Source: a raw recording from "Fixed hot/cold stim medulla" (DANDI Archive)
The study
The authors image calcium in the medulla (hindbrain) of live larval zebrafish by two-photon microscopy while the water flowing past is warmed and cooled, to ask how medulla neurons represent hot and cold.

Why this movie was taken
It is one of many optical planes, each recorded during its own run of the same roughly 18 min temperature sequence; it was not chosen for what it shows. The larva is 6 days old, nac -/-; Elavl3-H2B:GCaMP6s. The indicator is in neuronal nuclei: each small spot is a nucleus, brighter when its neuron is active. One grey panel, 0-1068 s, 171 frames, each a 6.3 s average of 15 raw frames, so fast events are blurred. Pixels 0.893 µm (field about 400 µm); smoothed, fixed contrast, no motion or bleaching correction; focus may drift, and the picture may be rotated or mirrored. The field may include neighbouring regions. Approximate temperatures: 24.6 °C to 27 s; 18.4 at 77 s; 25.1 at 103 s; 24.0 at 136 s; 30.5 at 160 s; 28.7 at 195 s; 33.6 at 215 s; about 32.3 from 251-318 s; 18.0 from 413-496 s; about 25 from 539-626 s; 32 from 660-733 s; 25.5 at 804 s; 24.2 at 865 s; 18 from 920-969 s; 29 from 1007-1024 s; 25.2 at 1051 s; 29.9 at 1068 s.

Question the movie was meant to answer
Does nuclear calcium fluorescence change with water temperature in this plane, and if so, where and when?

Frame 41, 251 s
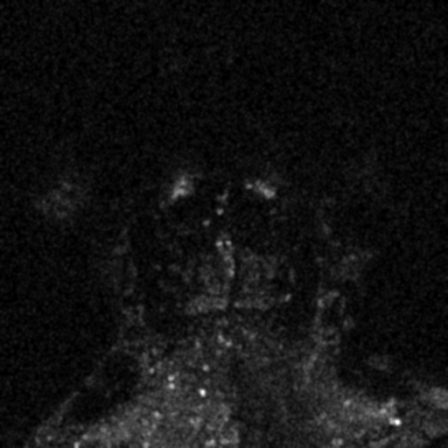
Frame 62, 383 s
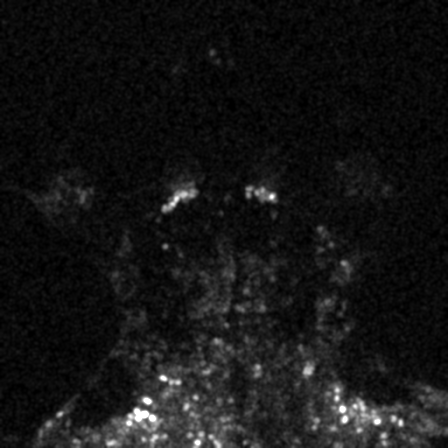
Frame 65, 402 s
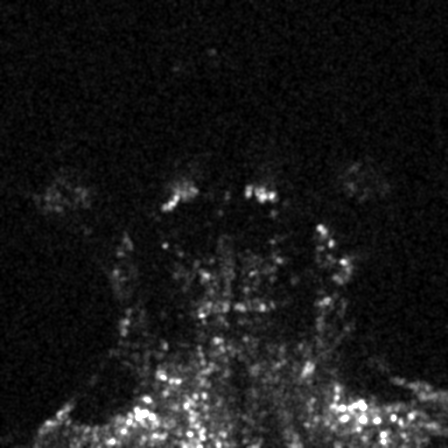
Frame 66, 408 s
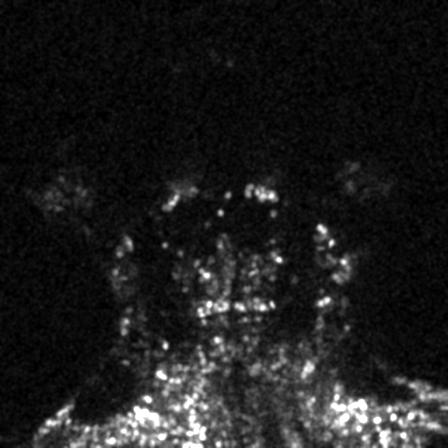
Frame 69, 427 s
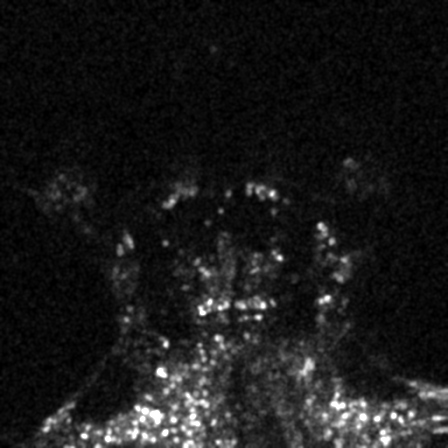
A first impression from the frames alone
One lateralised cell assembly flashes for one or two frames in every warming. Seen: much the same compact set of midline-group nuclei lights at 163-170, 207, 220, 647, 659, 1024 and 1068 s, always near 29-34 °C. The same side dominates at 647 and 1068 s. The set hardly overlaps the midline cells lit in cold, and the 1024 s burst comes at the end of a hold. Known: a slow nuclear indicator averaged over 6.3 s smears spikes, so the underlying volleys are probably short and strong. Inference: these look like discrete motor or decision events made likelier by warmth, not a temperature readout. The fixed side could be a turn bias, uneven flow or a tilted plane.

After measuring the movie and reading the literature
One-sided hindbrain cell group flashes around heating
In one recording from one zebrafish larva, a small group of deep hindbrain neurons, mostly on one side, flashed for about six seconds during or soon after warming to 29 °C or more, stayed quiet while the water stayed hot for longer, and was largely a different set from the neurons that respond to cold.

Two things could not be tested: whether the fish moved its tail, and what the raw frames show within each 6.3 s average. Cause and mechanism are therefore open.

The flash is there. In one movie, a group on the image-right of the midline, caudal to the transverse bands, rises by 0.46-1.36 dF/F (13-37 noise SD) at 170, 220, 647, 660, 1024 and 1068 s, with smaller rises at 163 and 207 s. All eight events favour the right. The four strongest share their nuclei (r 0.74-0.92); weaker ones match less well. The pattern is unlike the cold pattern, although five of the eight top nuclei also rise in cold.

Warming moves the tissue. Slow displacement is not the cause: frame 105, between two flashes and at the same shift, is silent, as are other shift-matched frames. A brief twitch is not excluded. Structures away from the group are blurred at 1068 s and mildly so at 207, 647 and 1024 s, but not at 170, 220 or 660 s. A twitch could be an artefact or the fish trying to swim. Averaging could hide it, but would not by itself create a recurring set of nuclei.

Timing narrows the first reader's account. With windows computed from temperature, flashes fill 6 of 16 hot-and-rising frames, 3 of 45 hot-and-not-rising frames and 0 of 71 frames at 21-28 °C (p = 0.015). My earlier count, 8/20 against 0/37, used windows drawn after seeing the flashes. Two strong flashes come just after the rise. The group is thus not a temperature readout; it acts around heating that reaches about 29 °C, and not in every warming.

The side is not fixed in the fish. A separate run at plane 17 has a left-dominant event, with left rostral cells, and plane 6 has one too. This suits a turn, by inference. In the main movie the side rests on about five heating steps, so chance, run-long bias or uneven flow remain possible; a tilted plane is less likely, because left cells respond in cold.

Timing repeats cleanly in plane 17 of this fish, not significantly in plane 6, and in plane 4 with faulty registration and events in steady heat. Two other fish, in unmatched planes, show none.

The record reports no result and no source paper was found (a check and searches). The nearest opened work, PMC10310322, already reports hindbrain rate-of-heating neurons and medial swim-start neurons; PMC3752323 reports turn-specific ventromedial neurons. What is left is a compact, mostly one-sided example in one recording.

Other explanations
1. Movement artefact, slow or within one frame (about 15%, raised after the blur test). For: 2-5 px shifts with warming; local structure correlation falls to 0.74-0.83 in burst frames; blur at f171 and mildly at f104, f164, f34; f104 falls to baseline in one frame. Against: f105 has the same shift and no signal; shift-matched frames silent; f28, f36 and f106 show no blur; left cells in the same plane change little; after f164 nuclei fade individually (0.02-0.83); fast decay occurs in 27-56% of warm events in all six movies. Slow displacement is largely excluded; a twitch is not.
2. Spontaneous motor events more frequent in warmth (about 15%). For: brief flashes, two of them after the rise. Against: silence in sustained heat, none at 21-28 °C (0/71).
3. Tilted plane as the cause of the asymmetry (about 20%). For: uneven deep field. Against: both sides hold cells that respond comparably in cold. Left partners could still lie out of plane.
4. Fixed asymmetry of the fish (below 5%). Against: left-dominant events in z17 and z6.
5. Lateral-line response to flow changes (about 10%). Flow was not recorded in what I have.

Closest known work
Nearest: PMC10310322 (opened; MINE, eLife 2023). Same: H2B:GCaMP6s larvae under heat; a temperature cluster that computes the rate of heating over short timescales, almost only in hindbrain; swim-start cells in medial hindbrain; turn cells in mid- and hindbrain. Differs: laser heat, tail recorded, population statistics. Left as new: a compact, mostly one-sided group seen flashing in a hot/cold flow sequence and largely separate from adjacent cold cells, in one movie.
PMC3752323 (opened): ventromedial hindbrain spinal projection neurons, direction-specific and graded with turn angle; no heat, identified cells.
PMC3674334 (opened): left-right segregated hindbrain activity, inferior olive included, in optomotor turning; no heat.
PMC4841782 (opened): ARTR biases turns; ventromedial cells correlate with turning on shorter timescales.
PMC10171858 (opened): temperature shortens left-right persistence of the ARTR; slow alternation, not onset flashes.
PMC8456632 (opened): turning fraction 0.3 to 0.8 and flipping probability 0.22 to 0.45 from 18 to 33 °C, which goes against a fixed side in heat.
PMC12151342 (opened): mixed thermal and motor neurons. PMC10883660 (opened): inferior olive, visual tuning. PMC5985529 (Haesemeyer 2018): not available.

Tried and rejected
Slow displacement as the cause: rejected by shift-matched frames, especially f105. Brief movement: tested by sharpness, not rejected; blur at f171 and mildly at f104, f164, f34. Saturation: 0.05% of pixels. Fast decay as proof of artefact: rejected. Absolute brightness test: not decisive, quiet frames reach 0.467 in the box. Hand-drawn onset windows: replaced by rate-defined windows, which weaken the locking. Fixed side across planes: rejected. Symmetric volleys near 24-25 °C in other runs (z6 f96; fish 89 f89, f132, f159) show that short hindbrain volleys do not need heat, though none occurred in this group. Cell identity (inferior olive, raphe, reticulospinal) not fixed without an atlas. Averaging: 15 raw frames per frame blur timing and could merge a twitch with a flash, but would not create a recurring set of nuclei; contrast is fixed and no frames are projected or excerpted.

